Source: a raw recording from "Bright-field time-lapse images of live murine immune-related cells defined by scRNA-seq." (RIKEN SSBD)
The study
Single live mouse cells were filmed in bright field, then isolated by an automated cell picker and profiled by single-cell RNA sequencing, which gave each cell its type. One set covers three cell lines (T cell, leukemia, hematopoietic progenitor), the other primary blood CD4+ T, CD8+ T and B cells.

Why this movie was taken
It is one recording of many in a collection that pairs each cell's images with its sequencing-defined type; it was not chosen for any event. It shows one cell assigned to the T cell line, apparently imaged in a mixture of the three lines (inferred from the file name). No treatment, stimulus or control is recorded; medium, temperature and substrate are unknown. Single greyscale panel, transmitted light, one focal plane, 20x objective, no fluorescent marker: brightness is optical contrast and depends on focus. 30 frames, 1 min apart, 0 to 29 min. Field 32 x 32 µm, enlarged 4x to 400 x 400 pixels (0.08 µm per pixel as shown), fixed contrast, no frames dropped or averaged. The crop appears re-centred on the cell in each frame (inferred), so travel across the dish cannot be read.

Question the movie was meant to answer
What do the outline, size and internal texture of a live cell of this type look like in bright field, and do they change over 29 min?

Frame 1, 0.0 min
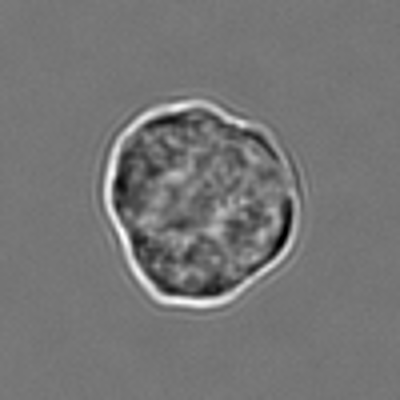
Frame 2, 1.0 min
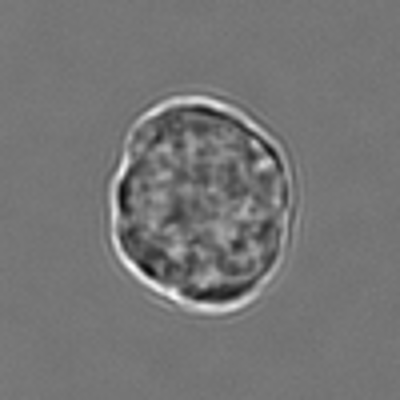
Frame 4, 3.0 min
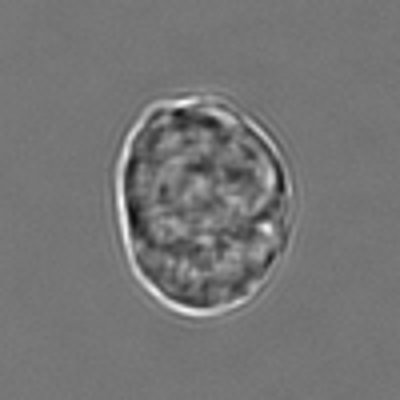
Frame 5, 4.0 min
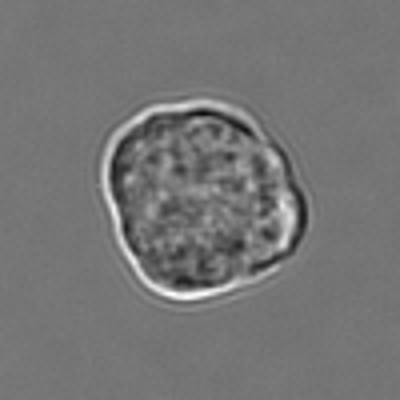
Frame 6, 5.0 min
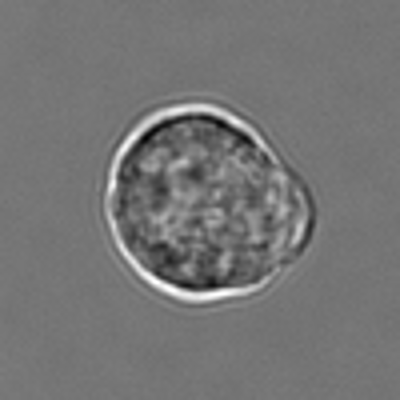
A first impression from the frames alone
A rounded cell with no lamella or uropod keeps one side of its cortex weak for half an hour. Frames: lobes, caps or crumpled borders return to the same side or its lower shoulder at 3-5, 12-15, 17-18, 21-28 and 29 min, while the opposite flank mostly keeps a firm, strongly refracting border. The earlier analysis found mean border contrast on the restless side less than half that of the far side, a bias not shared by other cells. Known: bleb sites depend on local membrane-cortex attachment and contractility, and a single bleb lasts only a minute or two. Inference: individual blebs are short-lived but the site outlasts many of them, so a slower polarity or attachment cue may persist beneath them. The cap at 9 min, at one end of the cell, is only partly in line with this bias. A lasting tilt or adhesion of the cell is the main rival.

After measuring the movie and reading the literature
One side of a T cell repeatedly loses focus
In one rounded mouse T-line cell, the border on one side flipped from bright-outside to dark-outside in 18 of 30 frames (1 of 30 on the opposite side), yet the outline was not shown to move more there, so this is better read as an edge or lobes at another height than as proof of a weak cell surface.

First, what failed. A weak cortex should make the restless flank move more, and that was not shown. With an edge measured independently of overall contrast, the right side moves 1.08-1.17 times as much as the left (p 0.14 to 0.017 by edge definition), with fine shape 1.20-1.33 times rougher. Artificially dimming one side of another cell raised these measures from 1.19 to 1.56 and from 1.23 to 1.74, so dimness alone can create such values. The test is also weak: added 0.8 um lobes barely shift it. Height, cortex proteins and travel cannot be tested in a re-centred single-plane crop.

What is seen, in one cell, is a lasting optical asymmetry. The right border is about half as bright as the left (41 vs 79 grey levels) in 30 of 30 frames, and correcting for four other motile cells leaves this unchanged. With 10- and 15-frame blocks the contrast test weakens to p 0.041 and 0.19: one slow record holds few independent samples. More telling, the border on the right often reverses, dark outside and bright inside: 18 of 30 frames, against 1 of 30 opposite and 0-2 of 30 in four other motile cells. Counting bouts without choosing a side, 7 of 8 fall on the right (p 0.003); the exception is the cap at 9 min. Between bouts, at 6-11 and 16-17 min, reversal is essentially absent, and brightness is unrelated from minute to minute. The result holds at native resolution and three thresholds, so enlargement did not produce it. The re-centred crop cannot create inversion but hides travel, and one focal plane can produce it through height alone.

A bright-field phase edge swaps its bright and dark sides on crossing focus (established optics). A nearly still leukemia cell with a faint rim shows inversion in up to 30 of 30 frames, so blebbing is not required. The simplest account, an inference, is a margin at another height, through tilt or low flat lobes, with real lobes such as that at 4-5 min: about 60%. Lasting weak attachment gets about 20%, a hidden front about 12%. Small shared optical effects exist: three of six cells have dim sides near image right, but far weaker in the motile ones.

The record reports nothing on this and no paper was found. The nearest known result is one-sided blebbing of HT1080 cells under CK-666, away from vimentin (PMC10778383). What is left as new is one untreated rounded T-line cell whose border events return to one flank for half an hour. A z-stack with a membrane marker every few seconds would decide.

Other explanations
1. Lasting local weakness of membrane-cortex attachment with repeated blebs (the reader's reading), about 20%. For: 7 of 8 inversion bouts on one side, with a gap of up to six minutes bridged, p 0.003. Against: motion excess only 1.08-1.17 and within what the dimming control can create; no cortex marker.
2. A hidden front: low ruffles or a small lamella on one side of a weakly polarised cell, about 12%. For: one-sided, intermittent, flat-looking caps. Against: no sustained elongation; travel cannot be read.
3. Fixed optics, oblique lighting or processing, about 5%. For: mild top/bottom rim brightness in all six cells (second-harmonic axis 65-94 degrees); dim directions of 3 of 6 cells lie within 20 degrees of image right (1, 20, 354; the last not significant), and what little inversion two controls have is highest on the right (0.021 and 0.033; p 0.029 in one). Against: far smaller there, and the main bias is unchanged after dividing by those cells' mean profile.
4. Chance persistence in one slow record, about 3%: contrast p 0.041 and 0.19 with 10- and 15-frame blocks.

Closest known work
PMC10778383 (opened, passages): nearest. HT1080 fibrosarcoma cells under CK-666 bleb all round or show 'polarized blebbing' at one side, with vimentin filaments near the non-blebbing edge and away from the blebbing edge. Same: one-sided surface activity. Differs: drug-induced, fibrosarcoma, blebs and filaments imaged directly. Left as new: only an untreated rounded T-line cell (n = 1) with border events returning to one side for 29 min, not proved to be blebs.
PMC4328143 (opened, passages): contractility fluctuations switch progenitors from transient blebs to a stable polarised bleb front. Differs: one permanent large bleb and cortical flow.
PMC5532237 (opened, passages): contour geometry predicts bleb sites in Dictyostelium; more polarised cells need a front-back linker gradient. Differs: chemotaxing under agarose.
PMC7028084 (opened, passages): Arp3-depleted cytotoxic T cells are rounder and make transient blebs at the leading edge; none in controls. Differs: knockdown, migrating.
PMC2808253 (opened, passages): T cells on nocodazole bleb with less persistence while uropod-type ERM clusters remain. Differs: drug, migrating human line.
PMC5010735 (abstract in search only): alternating blebs and actin protrusions.

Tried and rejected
- Edge motion from a fixed-threshold outline: bias ran from none (p 0.99) to strong (p 0.004) with the threshold, because a dim rim moves the contour; replaced by a contrast-normalised edge, which the dimming control shows is still partly contaminated.
- First lobe-injection power test: frames were independently rotated, creating false motion; rejected.
- Direction test on the six right-flank bouts (p 5e-05): circular, since the side chose the bouts; the side-blind version (7 of 8, p 0.003) is used.
- Rim dimness predicting later edge motion: rho -0.25, p 0.18.
- Shared illumination gradient as sole cause: rejected.
- Interior texture as independent proof of tilt: inconclusive.
- Plate15_15 outlines and inversion fractions are uncertain because its rim is faint.
- Searches for the source paper and for circus-type or repeated-site blebbing gave no closer match.

